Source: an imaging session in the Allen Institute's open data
# VIP cells in one mouse's visual cortex come to answer a missing image within an hour

For the first twenty minutes of this session, a small group of inhibitory neurons in a mouse's primary visual cortex barely reacted when an image failed to appear on time. By the last twenty minutes, their average response to that gap was about four times their response to a changed image, the event that earned the mouse its water. When the images stopped altogether, the cells burst into activity although the mouse sat still, and some stayed active for five minutes.

A response to missing images is known as a mark of these cells when the images are familiar. This mouse was in only its third session with these pictures. The recording may therefore have caught the circuit between its novel and familiar modes, although one session cannot separate growing familiarity from other things that change over an hour, such as thirst.

## The circuit and the experiment

The cells are interneurons that express vasoactive intestinal peptide (VIP). Other work has shown that they mainly inhibit somatostatin interneurons, which in turn inhibit the dendrites of excitatory pyramidal cells. Active VIP cells can thus release pyramidal cells from inhibition. Somatostatin cells inhibit VIP cells in return, so the two types compete. VIP cells also receive input from frontal cortex and from the acetylcholine and noradrenaline systems that accompany arousal.

An earlier study of this task compared whole sessions (Garrett and colleagues, eLife 2020, PMC7043888). Novel images drove VIP cells. Familiar images suppressed them, and the cells instead ramped up between images, most strongly when one was omitted. That study left open how quickly one mode gives way to the other.

Here 13 VIP cells were imaged with the calcium indicator GCaMP6f, 175 µm deep in layer 2/3 of a 140-day-old male mouse. One of eight natural images flashed for 0.25 s every 0.75 s, with grey in between, and the mouse earned water by licking when the image changed. On 183 occasions a flash was omitted. Five minutes of grey screen came before and after the hour of task, and a repeated film ended the session. The mouse had been trained on other pictures and had met omissions in five earlier sessions.

It caught 66%, 69% and 28% of changes in the three successive thirds of the hour, and licked on 5 of 30 sham changes. It took its last reward at 53.5 minutes.

Activity is given as percent change from resting fluorescence, averaged over all 13 cells unless stated, with standard errors. The resting level includes a large background, so changes in dim cells are understated and four bright cells supply about three-quarters of the fluctuation in this average.

## The response to omission grows from almost nothing

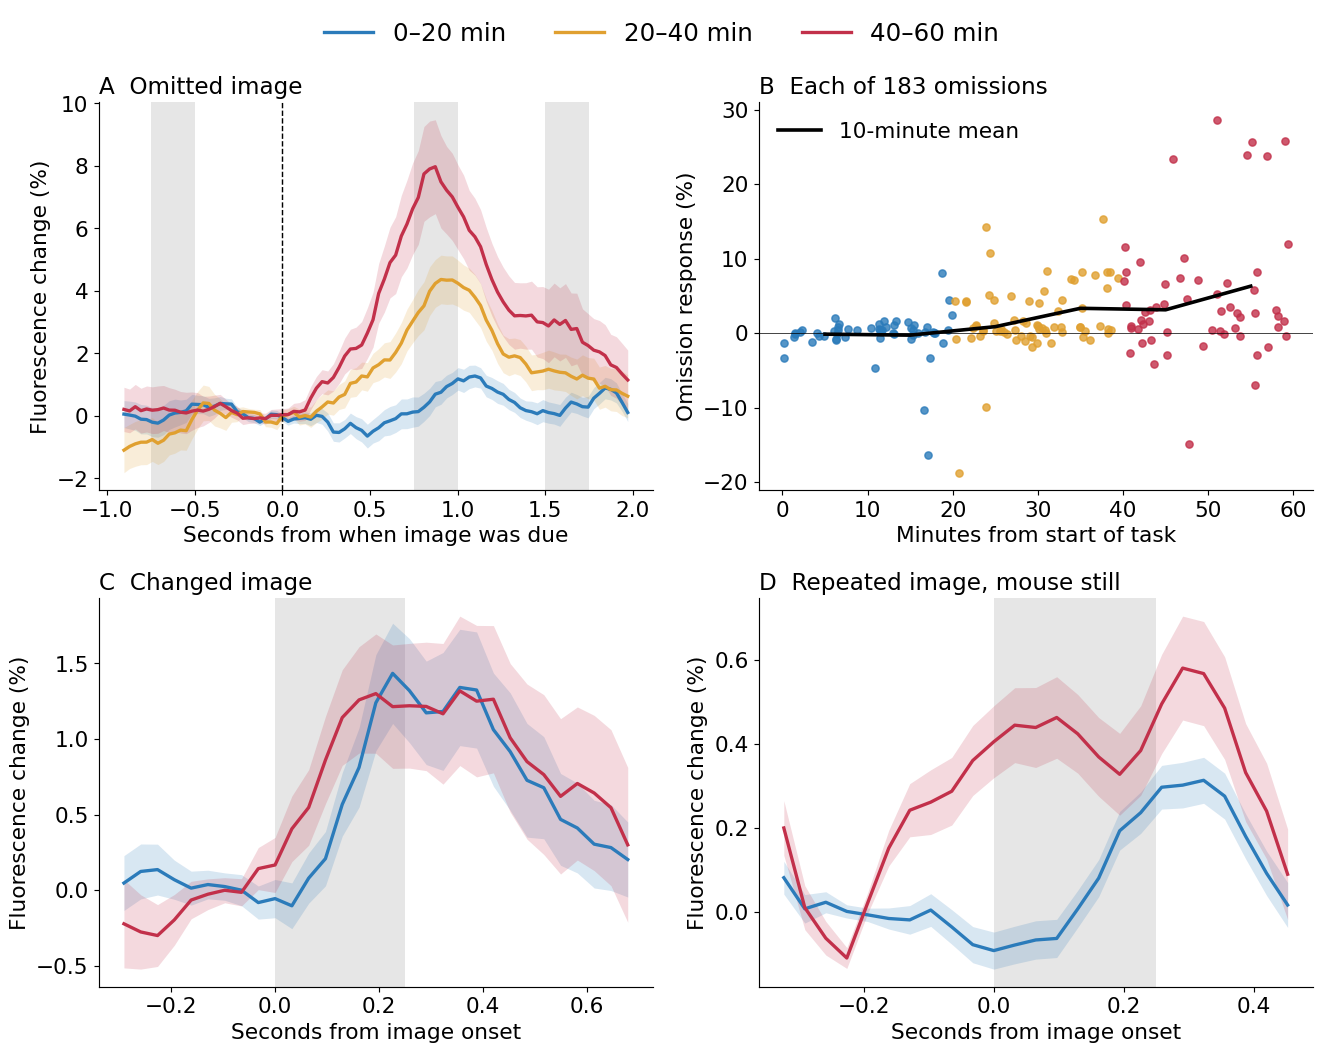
*Mean activity of the 13 cells early, midway and late in the task. Grey bars mark images and coloured bands show standard errors. D is limited to times when the pupil was also small. The panels have different vertical scales.*

Over the whole session, 8 of the 13 cells responded to omissions more than to randomly shifted times in the image sequence. That figure hides a large change. Measured in the last third of a second of the gap, the population response was −0.2 ± 0.4% in the first twenty minutes, 2.0 ± 0.6% in the second and 4.7 ± 1.1% in the third. Its rank correlation with time was 0.36 (p < 0.000001). Six cells showed the growth individually, and none declined significantly.

Once present, the response was a ramp. It became visible about 0.2 s after the image was due and climbed until about 0.1 s after the next image arrived. It was also erratic. Responses large enough to exceed 97.5% of ordinary image cycles followed 1 of 56 early omissions, 13 of 70 in the middle and 19 of 57 late. Even at the end, most omissions produced little.

Several simple explanations fail. The pupil widened over the hour, but with the mouse still and its pupil equally small, the response still rose from 0.3 ± 0.3% to 5.2 ± 2.0%. The plane of focus appears to have drifted, since seven cells dimmed and six brightened, but the response grew in both groups: from 0.4% to 3.9%, and from −0.9% to 5.6%. Brain movement during omissions showed no such trend. Nor did the growth wait for the mouse to give up. It was clear by the middle third (p = 0.001), when performance was as good as at the start.

A stronger rival remains. The cells became more active in general. While the mouse was still, their activity rose from 2.4% to 3.2% and the firing inferred from it doubled. Large rises in ordinary image cycles also became commoner, from 0.6% to 4.5% of cycles, and one of the strongest omission responders gave about six times more signal in later runs than in the mouse's first. A slow gain in excitability could have lifted an existing, hidden ramp above the threshold for firing.

My guess at the mechanism is a shift in the contest between VIP and somatostatin cells. As the images are repeated, each flash may recruit more inhibition onto VIP cells while a steady excitatory drive builds underneath. A long gap would then uncover that drive. Neither input was recorded here.

## The cells add a ramp and keep their response to a changed image

A uniform gain in responsiveness should have enlarged the response to images too, and it did not. A changed image evoked 1.1 ± 0.3% in the first third and 1.1 ± 0.4% in the last. Six cells responded more to changes than to repeats. Across the hour a change evoked 1.0% and an ordinary repeat 0.2%, and most of the extra response was gone by the next flash. This is what adaptation of the visual input to a repeated picture would produce.

The ordinary image cycle did change. Early on, the cells were quiet before each flash and rose afterwards, peaking about 0.3 s after its onset. Late in the hour they began climbing about 0.2 s before the flash. With the mouse still and the pupil small, this advance rise went from −0.05 ± 0.04% to 0.40 ± 0.08%. The rise after a repeat shrank from about 0.3% to 0.1%, probably in part because it now started from this higher level.

Inferred firing, nearly all of it from five bright cells, lost most of its lock to the image. Outside running, the window from 0.10 to 0.35 s after image onset, a third of the cycle, held 72% of the firing in the first twenty minutes and about 40% thereafter. Running supplied most of the later firing, and by the last twenty minutes only 23% of that fell in the window. The early concentration remained without the most image-driven cell.

The late population therefore kept some of the image response described for novel pictures while gaining the ramp described for familiar ones. The two can coexist, and may rest on separate inputs. The small ramp and the omission response appeared together and may be one process, normally cut short by the next flash, although a cell's advance rise did not predict the size of its omission response. Electrical recordings in this task favour a single process: firing in visual cortex ramps through the moment of omission without a break (Science Advances 2025, PMC12094227). The ramp need not mean that the cells predict the image.

## The end of the images releases a few cells for minutes

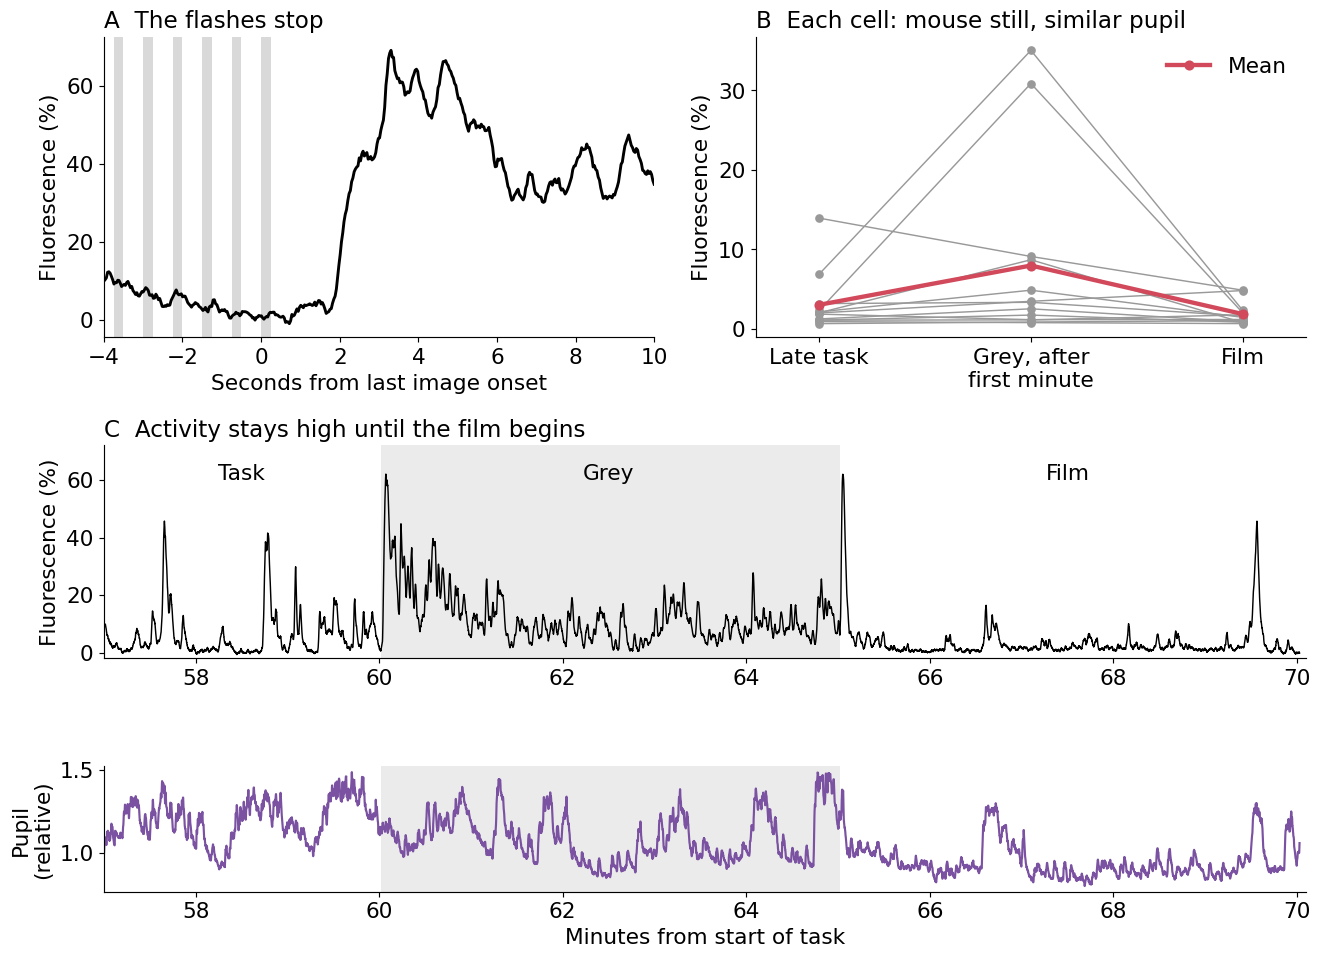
*Population activity when the task ended. Shading marks images in A and the grey screen in C. In B, each grey line is one cell, compared during stillness and within the same range of pupil sizes.*

The end of the task was in effect an omission that never ended. The first missing flash brought only a small rise. Then, about 1.9 s after the last image began and 0.4 s after a second flash would have been due, the population surged. It averaged 48% over five seconds, and all 13 cells took part. No five seconds of stillness during the task had exceeded 27%. The mouse did not run or lick, and its pupil barely changed.

Activity averaged 27% over the first half minute and then settled on a plateau. After the first minute, with the mouse still and the pupil in a matched range, it stood at 8.0%, compared with 3.0% late in the task and 1.9% during the film. Two bright cells carried most of the plateau. One went from 2% in the task to 31% on grey, the other from 7% to 35%, and both fell to about 2% during the film. The start of the film first provoked a brief burst as high as the surge, so the cells may answer an abrupt change of scene in either direction.

Grey brought no such plateau before the task, when the same cells in the still mouse averaged only 1.4%. The pupil was smaller then, and the 15 s with a comparable pupil, which gave 1.5%, are a thin basis for comparison.

This transition happened once, so its timing is a single observation. It fits the idea that by the end of the hour some cells carried a strong standing drive that visual stimulation held in check. High-contrast gratings are known to suppress VIP cells in this area, while weak ones can excite them (eLife 2020, PMC7591255). A plateau lasting minutes is hard to explain as surprise at one missing picture.

## Rare runs dominate about half of the cells

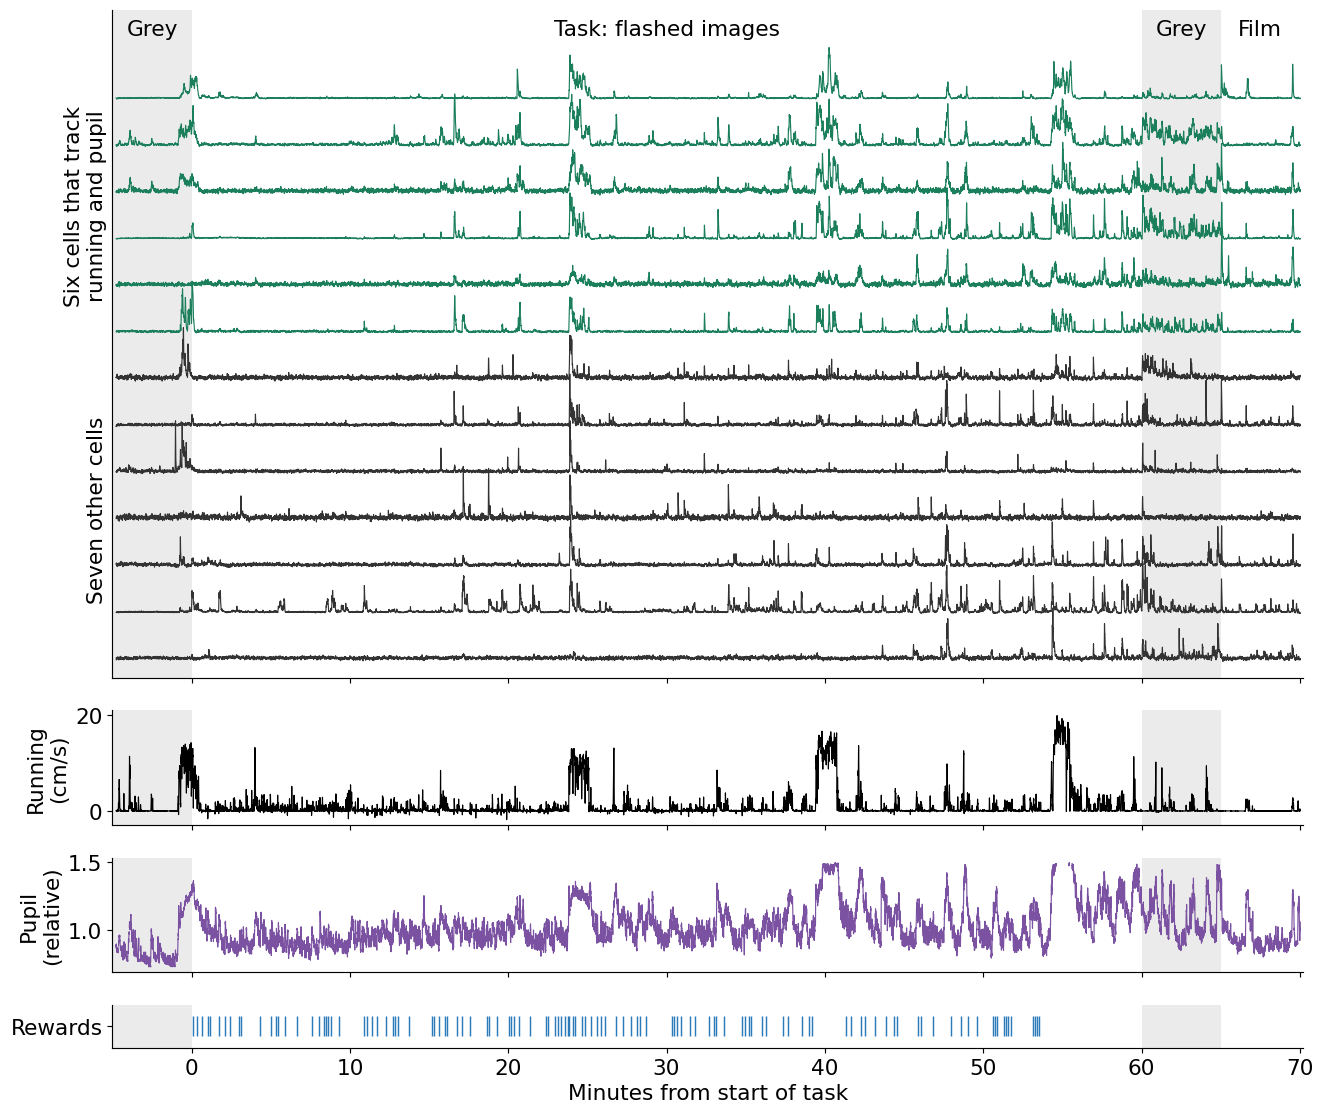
*All 13 cells through the session, each scaled to its own peak, with running speed, pupil width and rewards. The pupil could not be tracked at its widest.*

This mouse mostly sat. It made only four long runs, of strikingly similar length: 77, 77, 85 and 90 s, at about 10 cm/s. These runs filled 8% of the task, yet held 39% of the cells' summed fluorescence rise and 64% of their inferred firing. Population activity was 25% during these runs and 2.8% during stillness. Eleven cells were clearly more active in runs than at shifted times.

The cells differed greatly in how closely they followed the animal. In six, running and pupil size predicted 24–58% of the variance in held-out stretches of the task. In the other seven they predicted 4% or less. Several of those seven joined in near the start of a run and then fell quiet. The split was not simply one of signal quality, since the first group included dim cells and the second a bright one. Brain displacement added at most 2% to the prediction in any cell.

Activity tended to fade within a run. In the three runs that began during the task, it was 59%, 33% and 36% near the start, and 21%, 19% and 28% near the end, at similar speeds. Only the first decline was steady, as the other two were broken by bursts about as large as the opening one or larger. The remaining run went the other way, but the first images of the day arrived partway through it.

Acetylcholine is a probable source of the drive, since cholinergic axons in visual cortex signal whether a mouse is moving (eLife 2024, PMC11281783). The cells may differ in their sensitivity to it. The omission signal cut across the two groups. Six of the seven cells that tracked behaviour poorly responded to omissions, against two of the six that tracked it well. Yet those two gave the largest omission responses, and they were the pair that carried the plateau after the task.

## The cells partly share their favourite images, and the favourites shift

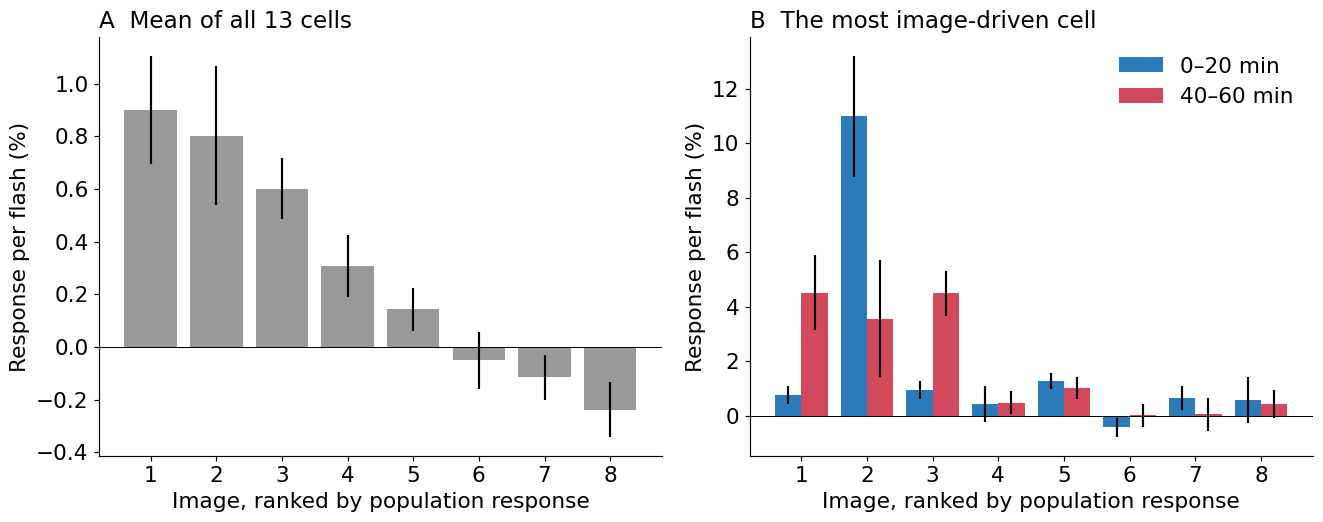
*Response to each of the eight images, with standard errors across runs of repeats. Both panels use the same image order.*

Eight of the 13 cells distinguished among the images. Three pictures drove the population best, at 0.6–0.9% per flash, while the least effective pushed it down by 0.2%. Preferences were partly shared. A cell's profile in half of the data correlated with its own profile in the other half at 0.49 on average, and with other cells' profiles at 0.23 (p = 0.02 against shuffled images). Neighbouring VIP cells probably sample the same local excitatory population, so a picture that suits this patch of the visual field would reach many of them.

The most image-driven cell did not keep its preference. Early on it responded almost only to one picture, the first shown that day, with 11% per flash against about 1% or less for the rest. By the last third that response had fallen to 3.6%. Responses to two other pictures had risen from under 1% to 4.5% each, and these were the population's other two favourites. The same cell acquired an omission response of 10%.

The change in preference exceeded chance (p = 0.002). No other cell showed a clear one alone, but the average of the other twelve shifted the same way (p = 0.01). Their responses to the same two pictures rose from 0.3% each to 1.2% and 0.8%. One guess is that the change lay in an input the cells share, such as the local excitatory population. Shifts in gaze or arousal could also have contributed.

## The signals say little about the mouse's next lick

The mouse was affected by omissions before the VIP population ramped to them. In the first third, when not already licking, it began to lick at 51% of the images that followed a gap, against 13% of ordinary repeats, as if the returning picture were new. The cells leaned the same way, responding with 1.1% against 0.3% for a repeat, though half of this came from the most image-driven cell. Recovery from adaptation during the longer gap could account for both.

By the last third, when the ramp was largest, these mistaken licks had dropped to 13%, along with licking in general. With time in the session accounted for, the size of a ramp did not predict a lick at the next image (correlation 0.02 across 135 omissions). The ramp is therefore unlikely to be what prompts the error. Likewise, while the mouse was still working, the response to a change was about the same whether it was caught or missed, at 0.8% and 1.0%.

Water did not excite the population either. Across 117 rewards, activity changed by −0.7 ± 0.6% although the pupil widened by 6%, and no slower rise followed in the next few seconds. This contrasts with the cortex-wide activation of VIP cells by reward reported during early learning of an auditory task (eLife 2022, PMC9683790). Rewards here may have been too well predicted to evoke it. Licking also moved the brain, which could hide a small response.

Evidence that one omission weakens the next was poor. After the first twenty minutes, an omission within 5 s of another evoked a smaller rise, 0.7% against 3.8%. But it started from a higher level and reached the same height, and inferred firing did not differ reliably. Calcium left over from the first response may explain the difference.

## The cells fluctuate together, above all in rare bursts

All 78 pairs of cells were positively correlated during the task, at 0.43 on average. Removing what running, pupil, licking and the stimuli predicted lowered this only to 0.36, but such predictions capture brief bursts poorly. Bursts filling just 1% of the task, mostly while the mouse moved, supplied about half of the shared fluctuation. With the mouse still, the correlation was 0.29. This remainder may reflect an unrecorded input or coupling among the VIP cells themselves.

Distance mattered little. Pairs closer than 100 µm correlated at 0.48 and pairs more than 200 µm apart at 0.35, a borderline trend (p = 0.06). It was clearer for fast fluctuations, but weakened once each cell's overall coupling to the group was allowed for. The brightest cells mostly lay close together, which could exaggerate it.

Three cells showed no reliable preference among the images, no clear response to changes and no repeatable response to the film. None was silent. All three responded to omissions, so their clearest visual signal concerned a picture that was absent. Even in the six cells that did follow the film, repeats correlated at only 0.07–0.13.

In this mouse, then, VIP cells carried a little information about which picture was present and much larger signals about movement and about the absence of pictures. The last of these changed substantially within an hour. If they inhibit somatostatin cells as they do elsewhere, the moments at which pyramidal dendrites are released spread from just after each image into the gaps between images. Whether that shift lasts overnight or is rebuilt each day would help to distinguish learning from a slow change of state.

